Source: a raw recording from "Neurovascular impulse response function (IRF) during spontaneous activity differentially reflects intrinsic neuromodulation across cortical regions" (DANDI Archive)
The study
The authors use widefield imaging of dorsal cortex in awake, head-fixed mice to ask whether the coupling between spontaneous neuronal activity and blood changes depends on neuromodulation. Pupil, whisking and body movement track arousal.

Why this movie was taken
It is one of many resting-state recordings, not chosen for its content; it may be uneventful. Female Thy1-jRGECO1a mouse, windows over both hemispheres, anterior up (possibly rotated or mirrored). Left: population neuronal calcium (jRGECO1a). Middle: norepinephrine (GRAB-NE). Right: total haemoglobin (blood volume, from reflectance). All show the same field as change from each pixel's clip median; brighter is more. Black is outside the exposed cortex. 181 frames, 0.3 s apart, 0-54 s, from a 10 Hz recording; every second middle and right frame is interpolated. No stimulus. Pupil (recording median 40% of eye diameter) is 31-33 until about 18 s, 37-43 until about 48 s, then 34-35; whisking and movement vary in brief bouts. Scale not recorded. Smoothed, contrast set per movie; single cells are not resolved. Fluorescence was corrected for haemoglobin absorption, but vessel artefacts can remain; no motion or bleaching correction was added.

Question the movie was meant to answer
How do calcium, norepinephrine and blood volume vary over space and time during spontaneous activity, and how do they relate to each other and to arousal?

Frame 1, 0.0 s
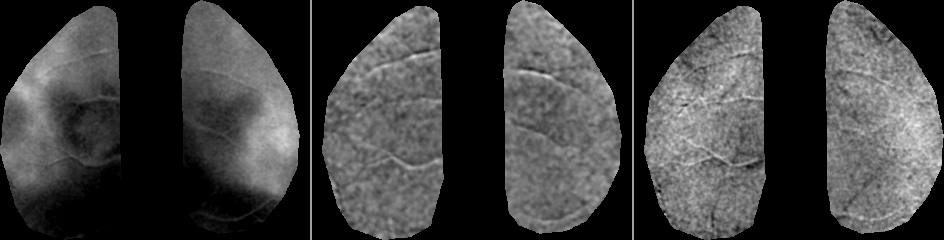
The dorsal cortex of this awake mouse gives mixed signs of arousal, with its regions out of step: the pupil is below its recording median, although body movement averages about three times its median over these first two seconds. Population calcium is high in lateral, probably somatosensory, cortex of both hemispheres, but low in posterior, probably visual, cortex and reduced in medial cortex between them. This rough mirror symmetry fits callosal links and shared thalamic input, both known from other work.

Thy1-driven jRGECO1a reports mainly excitatory pyramidal cells, pooling their spiking and local neuropil. Locus coeruleus axons spread through the cortex and release norepinephrine, which GRAB-NE reports; this release normally rises with arousal. Active neurons, interneurons and astrocytes relax arteriole muscle, so blood volume usually follows local activity by about a second, whereas norepinephrine can constrict the same vessels. The recording asks whether that coupling shifts as norepinephrine varies spontaneously.

GRAB-NE is now nearly even at a middling level, with none of calcium's regional pattern, as expected of a diffuse signal. Total haemoglobin is weakly patterned, slightly higher in lateral cortex of both hemispheres, more so in one, where calcium is also high, but one frame cannot show coupling. The thin lines follow surface vessels and probably reflect residual absorption or slight movement, not transmitter release.

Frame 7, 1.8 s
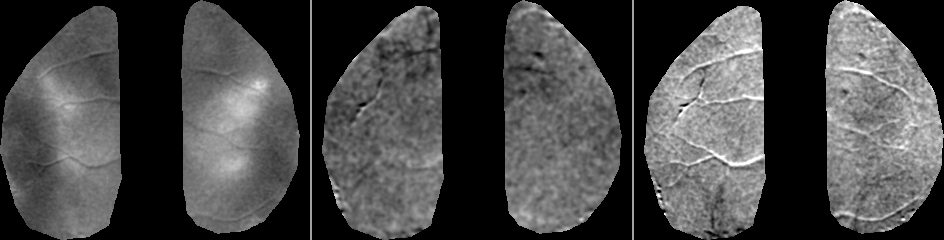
Pyramidal populations in the two hemispheres switch together between lateral and medial activity within a few hundred milliseconds. Calcium in lateral, probably somatosensory, cortex collapses by 0.3 s, rebounds at 0.6-0.9 s, then falls again. By 1.8 s activity sits in more medial patches, roughly mirrored across the midline, and posterior cortex has recovered from its initial low. In other work, quiet mice with small pupils show such large synchronous swings, with callosal and thalamocortical loops alternately recruiting and silencing areas. That probably applies here, but samples 0.3 s apart are too coarse to separate travelling waves from successive local bursts.

Blood volume does not follow each swing, as expected if slow arteriole muscle averages fast activity. Lateral cortex stays filled while its calcium flips; by 1.8 s the contrast flattens because the rest of the cortex has filled too, roughly doubling the mean rise to about 0.5 µM. GRAB-NE drifts slightly lower, mainly anteriorly, so the body movement of these first two seconds brings no visible norepinephrine surge. The sharper vessel edges at 1.8 s suggest slight brain movement, but edges cannot account for the broad haemoglobin rise.

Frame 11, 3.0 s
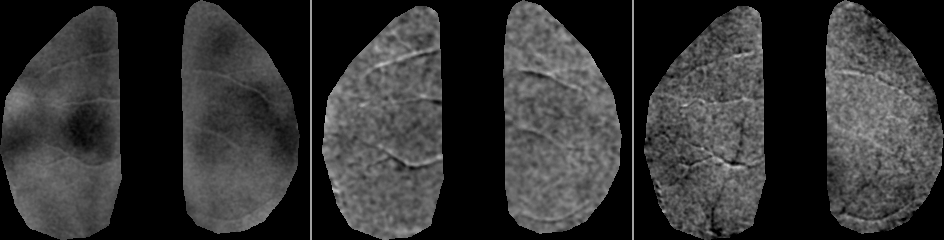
Both hemispheres' medial pyramidal populations finish their burst and fall nearly silent together. Calcium peaks at 2.1 s along mirrored diagonal bands of probably sensorimotor cortex, fades by 2.4 s and is below its median by 2.7 s. Because jRGECO1a clears over hundreds of milliseconds, spiking probably dropped soon after the peak. By 3.0 s the low is deepest in a medial patch of one hemisphere, while a small lateral patch there rises, so bilateral coordination is only approximate. Recurrent excitation curbed by inhibition and adaptation could produce this burst and pause, but calcium alone cannot identify the mechanism.

Total haemoglobin rises modestly over medial and anterolateral cortex, reaching roughly 0.5-1 µM by 2.4 s. That suits a response to activity building there since about 1 s, but much of the field is raised as well, so local coupling is uncertain. Haemoglobin then drops by about 1 µM across both hemispheres by 3.0 s, too fast and too widespread to be only the end of a local response.

GRAB-NE shows no sustained rise. The earlier anterior decrease was probably largely a vessel artefact, since its dark lines vanish or reverse by 3.0 s.

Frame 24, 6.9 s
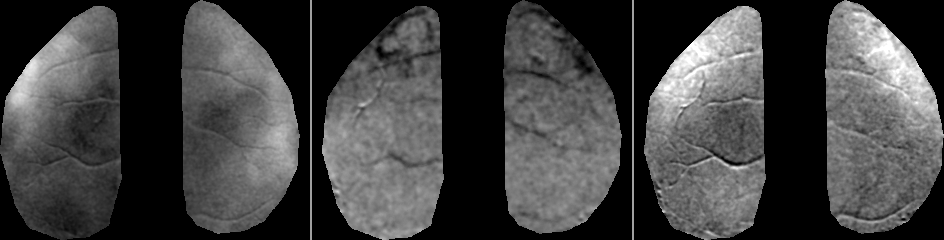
Blood volume now rises in matching anterolateral cortex of both hemispheres, the clearest sign so far of blood following neuronal activity. First the cortex passes through repeated, nearly field-wide calcium lows at 3.3, 3.9 and 4.5 s, probably synchronous pauses in pyramidal firing typical of a quiet state. Anterolateral calcium then climbs from 4.8 s and peaks on both sides at 6.0 s, while lateral cortex just behind it stays silenced, at 4-5% below its median, until it recovers by about 6.3 s.

Haemoglobin is still low anterolaterally at 6.0 s, begins rising by 6.6 s and is stronger by 6.9 s. A delay of less than a second from the 6.0 s peak fits arteriole dilation driven by active neurons, probably summing the repeated anterolateral bursts; an independent vascular oscillation remains possible. Medial cortex stays low in blood volume.

GRAB-NE gives no sustained rise while the pupil stays small: its brief brightening at 3.6 s is gone by 4.2 s. Its anterior dip at 6.9 s partly overlaps the haemoglobin rise, so residual absorption may explain it as well as reduced norepinephrine.

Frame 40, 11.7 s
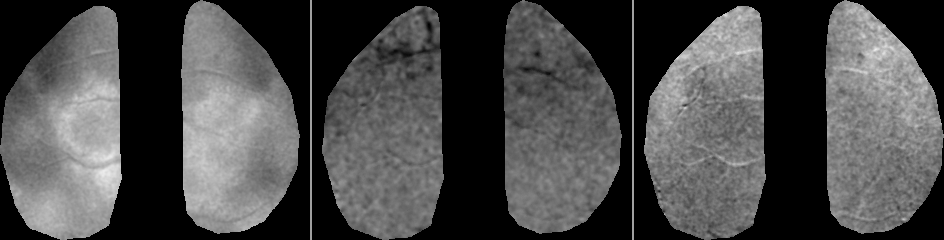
Cortical activity breaks its bilateral balance, then shifts from lateral to medial territory. Lateral populations burst first in one hemisphere at 7.2 s, then in the other at 7.5 s, and in both at 8.1 s. Mirrored anterolateral patches are quiet at 7.8 s, yet by 8.4 s one side erupts in a large burst that its partner only weakly matches, so local recurrent excitation or one-sided input probably outweighed callosal coupling. The burst is gone by 9.3 s. Lateral calcium rises bilaterally at 10.2 s, anterolateral cortex on the burst side falls deeply silent at 11.1 s, and broad medial and posterior activity follows at 11.7 s, when one hemisphere's medial patch is ringed by more active cortex.

Anterolateral blood volume peaks near 7.2 s, at about 2 µM, so the 8.4 s burst cannot have caused it. Lateral blood volume peaks bilaterally near 8.4 s, about a second after the lateral bursts, as arteriole dilation would. The anterolateral rise then subsides, lingering only slightly longer on the side of the 8.4 s burst, so blood volume does not simply scale with each calcium event.

GRAB-NE dips anteriorly at 7.2-7.8 s, where haemoglobin is highest, suggesting absorption. A wider drop at 11.4 s is already reversing by 11.7 s, so it is a flicker rather than falling norepinephrine.

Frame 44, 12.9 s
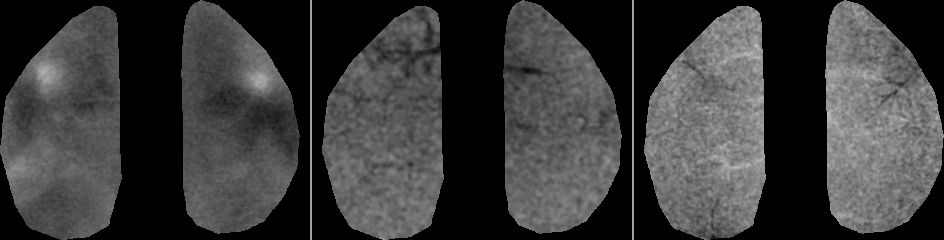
The pyramidal populations end their broad medial and posterior burst, and activity narrows to a small anterolateral focus in each hemisphere. Calcium fades over about 0.6 s; in one hemisphere it shrinks to a diagonal band whose anterolateral end is still active at 12.6 s. Both foci brighten by 12.9 s while lateral cortex just behind stays low, especially in that hemisphere. Callosal links or shared thalamic drive could align the foci, and inhibition may help confine them.

Blood volume changes differently by region. Medial cortex of both hemispheres gains close to 1 µM by 12.6 s, within a second of the 11.7 s burst there, a plausible local dilation. Meanwhile blood volume falls along branching vessels near the anterolateral foci just as their calcium rises. That probably reflects pial arterioles narrowing after the earlier dilation, perhaps as slow vasomotion. Whole branches darken without paired bright edges, which argues against simple brain movement. A posterior vascular tree has darkened earlier, by 12.0-12.6 s, so vessel tone varies regionally.

GRAB-NE flickers without a sustained rise and stays low anteriorly, consistent with low arousal.

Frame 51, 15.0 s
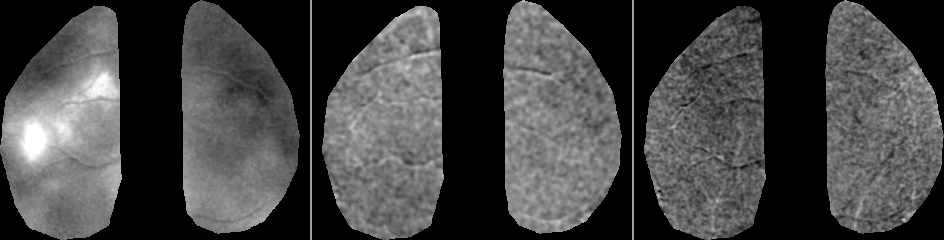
Pyramidal populations in one hemisphere erupt together at 15.0 s in a lateral focus and an anteromedial focus joined by a weaker band, while the opposite hemisphere stays low. The anterolateral foci had faded by 13.5 s. The same two sites rose together weakly at 14.4 s and dimmed at 14.7 s, so the network appears to reignite rather than spread outward from one focus. The sites probably are whisker sensory and motor cortex, reciprocally connected in other work; one-sided whisker input could explain the asymmetry, although whisking averages only its median level around this moment. Sharp vessel edges indicate slight brain movement, but cannot create these broad foci.

Blood volume falls widely by 13.8 s, extending the earlier branch narrowing. The posterior vessels then refill by 14.4 s, before the burst could affect them.

GRAB-NE recovers from its low to just above its median by 14.4 s and is back at the median by 15.0 s, so this is a small, brief recovery rather than a lasting release. Body movement and whisking were modestly raised at 12-14 s, so slight arousal may contribute, and haemoglobin fell during its first part, so reduced absorption may too. It gives no firm ground for noradrenergic constriction, because haemoglobin fell first.

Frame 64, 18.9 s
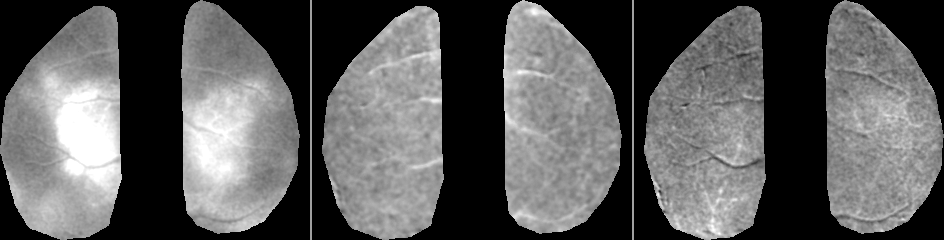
Pyramidal populations ignite a large medial burst in both hemispheres as the animal becomes more aroused, with the pupil enlarging from about 18 s and body movement rising to more than twice its median. Calcium first moves to mirrored lateral cortex at 15.6 s, collapses by 16.2 s, and returns medially, first in one hemisphere from 16.5 s and in both by 17.7 s. It dims at 18.3 s, then surges by 18.9 s, more strongly in the hemisphere of the earlier one-sided burst. The site may be limb and trunk sensorimotor cortex, so the recorded movement could have recruited it, though spontaneous synchrony could too.

Blood volume rises laterally in that hemisphere at 15.6-16.2 s, plausibly a response to the 15.0 s burst. Its posterior cortex drains to a marked low by 16.2 s, then refills along branching vessels by 17.7 s, before the medial burst.

GRAB-NE had fallen back by 15.6 s and stayed low. It brightens broadly between 18.0 and 18.6 s while haemoglobin is rising, so reduced absorption is an unlikely cause; norepinephrine release with the movement and dilating pupil is probable, apart from the bright vessel lines.

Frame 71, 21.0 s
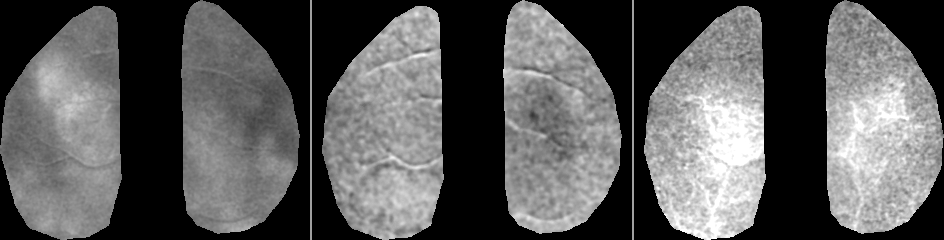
Blood volume now follows a strong pyramidal burst into the same medial, probably sensorimotor, cortex, the clearest local neurovascular coupling so far. Medial calcium peaks in both hemispheres around 18.9-19.2 s, fades by 19.8 s, re-ignites at 20.4 s and collapses by 21.0 s, leaving a weaker anterolateral patch on one side. Haemoglobin emerges medially by 19.8 s and keeps climbing as calcium falls, reaching about 2 µM and becoming strongest in the hemisphere with the larger burst. A lag of roughly 1-2 s fits arterioles dilating and summing both bursts. The rise also reaches branching and posterior vessels beyond the calcium core, so dilation conducted along vessels, or earlier vasomotion, probably contributes.

GRAB-NE keeps climbing to about 1.2% above its median at 19.8 s, then halves by 20.4 s but stays raised at 21.0 s, so norepinephrine probably rose with the larger pupil while blood volume was rising, not falling. Caution is needed: inert GFP changes much like GRAB-NE at locomotion onset in other widefield work (PMC12119086), and a control mouse with a norepinephrine-insensitive sensor shows similar-sized brightening with pupil dilation and movement. A GRAB-NE dip in one hemisphere's medial cortex overlaps raised haemoglobin; absorption could explain it, but the opposite side fills more without a matching dip.

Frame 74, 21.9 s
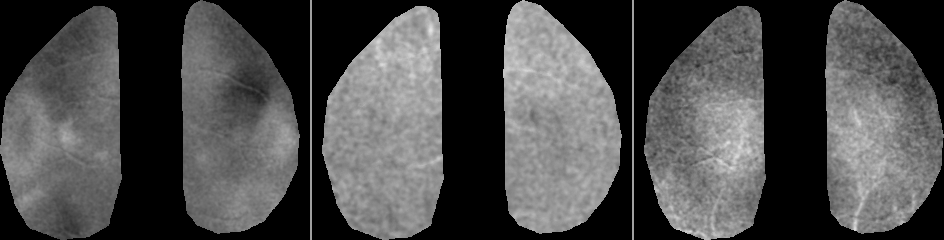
Pyramidal activity moves out of medial cortex into lateral, probably somatosensory, populations as the blood response to the earlier bursts recedes. The anterolateral patch left in one hemisphere shrinks by 21.3 s, while the opposite lateral cortex lights up and stays active through 21.9 s. Lateral calcium follows more weakly on the first side, with a small focus by 21.9 s. Cortex just anterior or medial to these sites is suppressed on both sides, so recruitment and silencing are again roughly mirrored, perhaps through lateral inhibition or shared thalamic drive.

Medial blood volume falls from 21.0 s, by about 1 µM within 0.6 s, but still exceeds surrounding cortex, fitting dilation relaxing after the drive ended. Blood volume drops across the rest of the field at the same time, so a widespread vascular swing adds to the local decline. Paired vessel edges at 21.6 s reveal slight brain movement.

GRAB-NE's one-sided medial dip fades alongside haemoglobin. That strengthens absorption as an explanation, without excluding local norepinephrine recovery. Over the field GRAB-NE stays modestly above its median while the pupil is large, with no new surge.

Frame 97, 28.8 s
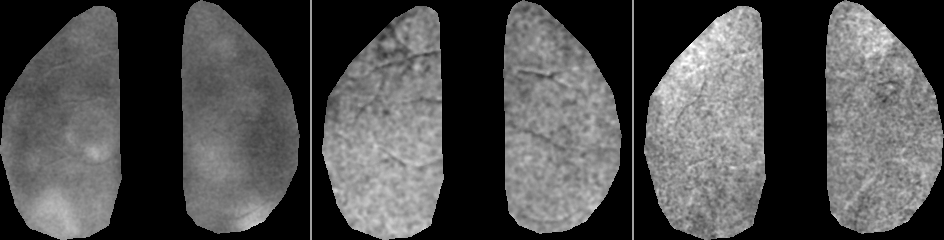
Blood volume now follows a sharp pyramidal burst into mirrored anterolateral cortex, repeating the earlier coupling there with a clearer neuronal trigger. Calcium moves from lateral to broad medial and posterior populations by 24.0 s, then one lateral focus by 25.2 s. At 26.1-26.4 s intense anterolateral foci, probably sensorimotor, ignite in both hemispheres while cortex just behind is suppressed. Haemoglobin over both sites is rising by 27.0 s and high by 27.6 s, when the foci are gone; the lag of about 0.6-1.2 s fits arteriole dilation. A second strong burst fills lateral cortex of both hemispheres at 28.2 s and passes to medial and posterior cortex by 28.5 s. Anterolateral blood volume is raised again on one side by 28.8 s, so it probably sums both bursts.

GRAB-NE swings by about 1% between successive samples. It brightens at 24.0 s with blood volume low and at 25.2 s with it raised, so it bears no fixed relation to vessel filling here. Blood volume is widely low at 26.4 s with GRAB-NE high, consistent with noradrenergic constriction, but a similar low and recovery have just occurred, so slow vasomotion is at least as likely. GRAB-NE then drops by 27.0 s, deepest where haemoglobin rises, so absorption probably contributes.

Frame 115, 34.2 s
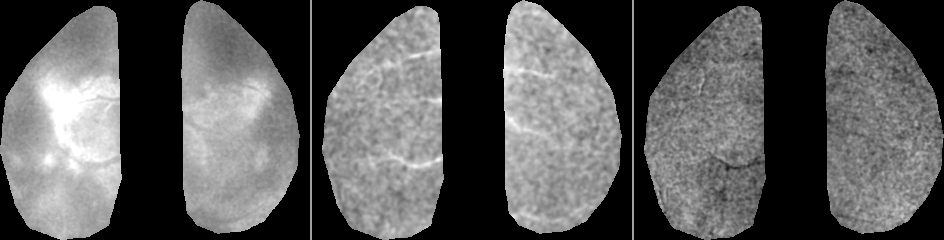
Nearly the whole dorsal cortex activates together at 34.2 s, the largest of three increasingly broad bursts. Until about 31.5 s pyramidal activity stays mainly lateral: a band in one hemisphere at 29.7-30.6 s, a focus in the other at 30.6 s, with medial cortex suppressed on both sides. At 32.1 s a bilateral burst reaches medial and anterior cortex for a single sample; one lateral focus returns at 33.0-33.3 s, and broad medial and posterior activity follows at 33.6 s. By 34.2 s calcium surges in one hemisphere's medial, probably sensorimotor, cortex, strongest around the rim of a less active patch, with a weaker partner opposite. Such breadth suggests shared thalamic or movement-related drive, amplified by recurrent excitation; whisking and body movement are both raised at 32-34 s.

The anterolateral blood volume rise fades by about 30.0 s, and the lateral calcium brings no clear local successor. Medial haemoglobin rises modestly in one hemisphere by 33.0 s, after the 32.1 s burst. The field then drifts back to about its median by 34.2 s, too soon for that burst's vascular response.

GRAB-NE brightens broadly at 33.6-34.2 s with the pupil enlarged. Norepinephrine release is plausible, and haemoglobin falls too little for absorption or constriction to be obvious.

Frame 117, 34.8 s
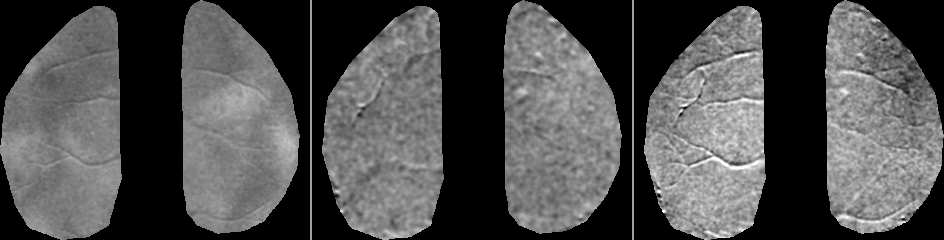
The pyramidal populations end their cortex-wide burst within about 0.6 s, and activity passes to lateral cortex. By 34.5 s only a weak rim remains in the more active hemisphere, with lateral cortex suppressed on both sides; by 34.8 s the rim is gone. The opposite hemisphere keeps a faint medial patch and lights a lateral, probably somatosensory, focus, with a weaker posterolateral rise across the midline. The jRGECO1a decay implies spiking stopped abruptly, probably through inhibition or adaptation.

Total haemoglobin rises over medial and posterior cortex of both hemispheres by 34.8 s, gaining about 0.6-1 µM where the burst was strongest, while anterolateral cortex on one side falls. The regional match and the delay of about 0.6 s after peak calcium fit early arteriole dilation. Paired vessel edges are sharp in this frame, but they recur about every 2 s in quiet periods too, probably from breathing, so they neither explain the broad rise nor mark a body movement.

GRAB-NE falls back to its median, so its brightening was brief; rising absorption probably contributes.

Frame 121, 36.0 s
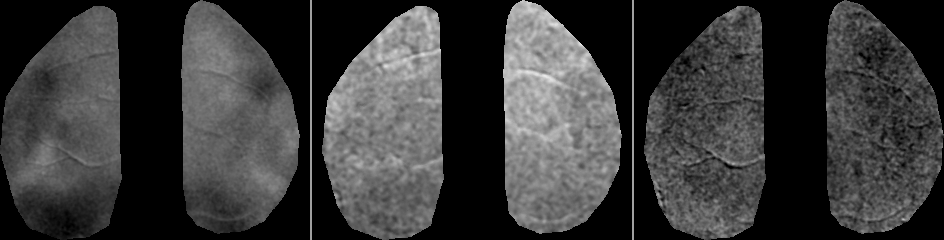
The visual areas fall silent while blood drains from the cortex. Pyramidal calcium drops in posterior, probably visual, cortex of both hemispheres from 35.1 s and stays low, deepest on one side by 36.0 s, suggesting withdrawn shared thalamic drive or active inhibition. Lateral, probably somatosensory, bursts alternate between hemispheres: one side at 35.1 s, the other at 35.4 s, the first again, more anteriorly, at 35.7 s. By 36.0 s only weak posterolateral patches remain, with mirrored anterolateral lows.

Total haemoglobin falls steadily across both hemispheres, by about 1.3 µM in 1.2 s, so the medial rise at 34.8 s was brief. Whole branches in one anterolateral cortex darken first, at 35.1-35.7 s, as the arterioles there probably narrow.

GRAB-NE changes little: it rises slightly in one hemisphere, stays near its median in the other and falls posteriorly. So large a blood loss with so small a GRAB-NE change gives no clear sign of a norepinephrine rise. The vessels may be constricting late to the stronger brightening at 33.6-34.2 s, but slow vasomotion or the undershoot after a brief dilation would look the same.

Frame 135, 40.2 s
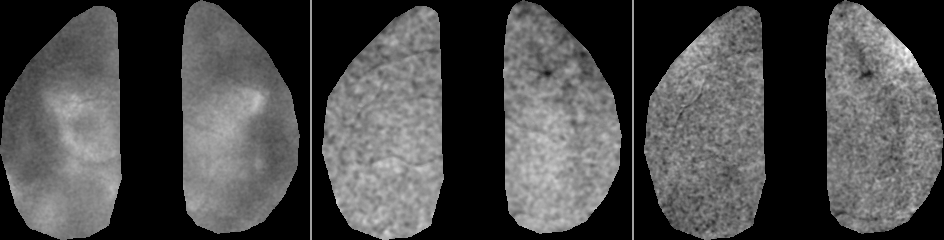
Pyramidal activity passes from lateral to anterolateral and then medial cortex, and blood volume rises anterolaterally in both hemispheres. One hemisphere fires a strong posterolateral burst at 36.6 s, gone by 36.9 s. Both lateral margins light up by 38.1 s, and at 38.7 s the opposite lateral cortex bursts while the first side's is suppressed. Mirrored anterolateral bands follow at 39.6 s. By 40.2 s medial, probably sensorimotor, populations are active and posterior cortex has recovered. One hemisphere again forms a rim around a quieter patch, as at 34.2 s, suggesting a fixed functional boundary.

The haemoglobin rise overlaps the 39.6 s bands after about 0.6 s, plausibly early arteriole dilation, strongest on one side. The 38.7 s lateral focus has no clear vascular successor.

GRAB-NE dips at 36.6 s while blood volume is still low, then rises by about 0.6% as the cortex refills by 37.2 s. Because both rise together, neither relief of noradrenergic constriction nor reduced absorption fits that refilling well; vasomotion is a simpler guess. GRAB-NE stays slightly raised from 38.4 s. Its anterior dip at 40.2 s partly overlaps raised haemoglobin, so absorption probably contributes.

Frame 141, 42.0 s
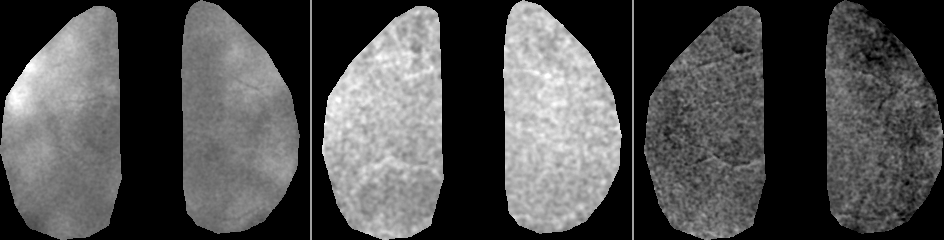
Cortical vessels fill briefly after the medial pyramidal burst, then lose blood as norepinephrine probably rises across both hemispheres. The medial burst and its quieter-centred rim persist through 40.5 s with lateral cortex suppressed, and the medial activity fades by 40.8 s. Calcium then stays raised over much of the cortex at 41.1-42.0 s, moving anterolaterally, and by 42.0 s one hemisphere fires a strong lateral burst, possibly in whisker or face cortex, with only a weak partner opposite.

Medial blood volume gains about 0.5-0.8 µM by 40.8 s, about 0.6 s after the burst, and the anterolateral rise lasts equally long. Total haemoglobin then falls widely, by about 1 µM. The opposite anterolateral cortex darkens earliest and strongly, its branches dark from 41.4 s as arterioles probably narrow.

GRAB-NE climbs steadily from 40.2 s to about 1.4% above its median at 42.0 s, fairly evenly, although blood loss is uneven. Its first step comes while haemoglobin is still rising, so reduced absorption cannot explain the onset, and whisking is above its median. This order fits noradrenergic constriction cutting short a local dilation, but vasomotion could coincide, and part of the later climb may be absorption.

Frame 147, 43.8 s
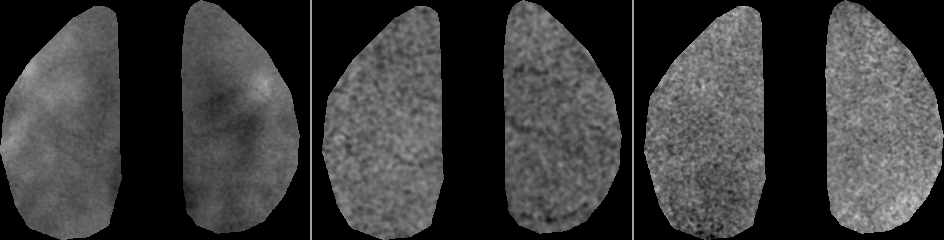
The high GRAB-NE signal ends abruptly as blood refills the cortex. It dips by about two-thirds at 42.6 s, is high again at 43.2 s, then falls by 2% across both hemispheres by 43.8 s. That fall is too fast to be read simply as norepinephrine clearing: in cultured hippocampal slices, GRAB-NE responses to puffed norepinephrine took many seconds to fall by half (PMC10272411). Haemoglobin rises over the same 0.6 s, so absorption probably contributes, but the similar refilling at 37.2 s came with rising GRAB-NE, so it is not the whole cause.

Haemoglobin recovers unevenly: the constricted anterolateral cortex begins refilling slightly by 43.2 s, when the opposite posterior cortex reaches its low. Widespread refilling by 43.8 s fits relief of noradrenergic constriction, but the early anterolateral recovery, with GRAB-NE still high, favours additional local dilation or vasomotion.

Pyramidal activity switches hemispheres: one lateral population collapses by 42.6 s as its counterpart fires, then both are suppressed by 43.2 s while medial and posterior cortex activates. The quieter-centred rim returns faintly at 43.5 s, supporting a fixed boundary; by 43.8 s, activity has moved anterolaterally, too recently to explain the refilling.

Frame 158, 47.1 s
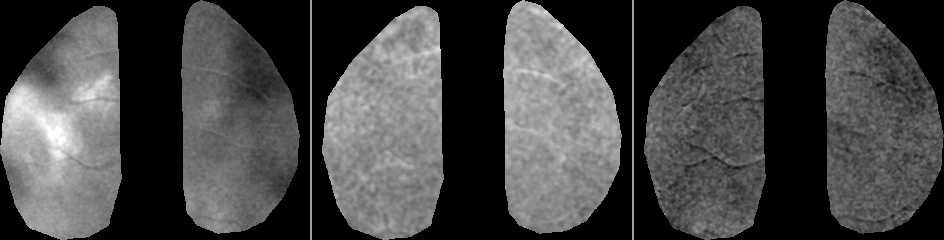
Blood leaves the cortex across both hemispheres despite strong bilateral neuronal bursts. Pyramidal activity rises in lateral, probably somatosensory, cortex of both hemispheres at 44.4 s. At 44.7 s almost the whole field drops steeply below its median, sparing mainly one lateral focus, probably a brief synchronous pause, before broad lateral activity returns at 45.0 s and reaches medial cortex at 45.3 s; all fades by 45.6 s. Only a small, brief lateral refilling follows. Branching vessels in one hemisphere's anterolateral cortex darken from 44.4 s, partly refill at 45.6 s and drain again by 46.8 s, and the refilled posterior cortex loses blood after 45.0 s, leaving haemoglobin low across both hemispheres at 47.1 s.

GRAB-NE flickers: it rises at 45.6 s, returns to its median at 46.2-46.8 s and is brightening again at 47.1 s. The vessels therefore drain while GRAB-NE is near its median, so vasomotion explains this loss at least as well as noradrenergic constriction.

The usually quieter medial patch becomes modestly active at 45.9 s. One lateral cortex bursts at 46.8 s; at 47.1 s a burst in the opposite hemisphere skirts its patch, joining a diagonal lateral band with a separate anteromedial focus. The paired sites resemble the 15.0 s burst, perhaps linked sensory and motor areas.

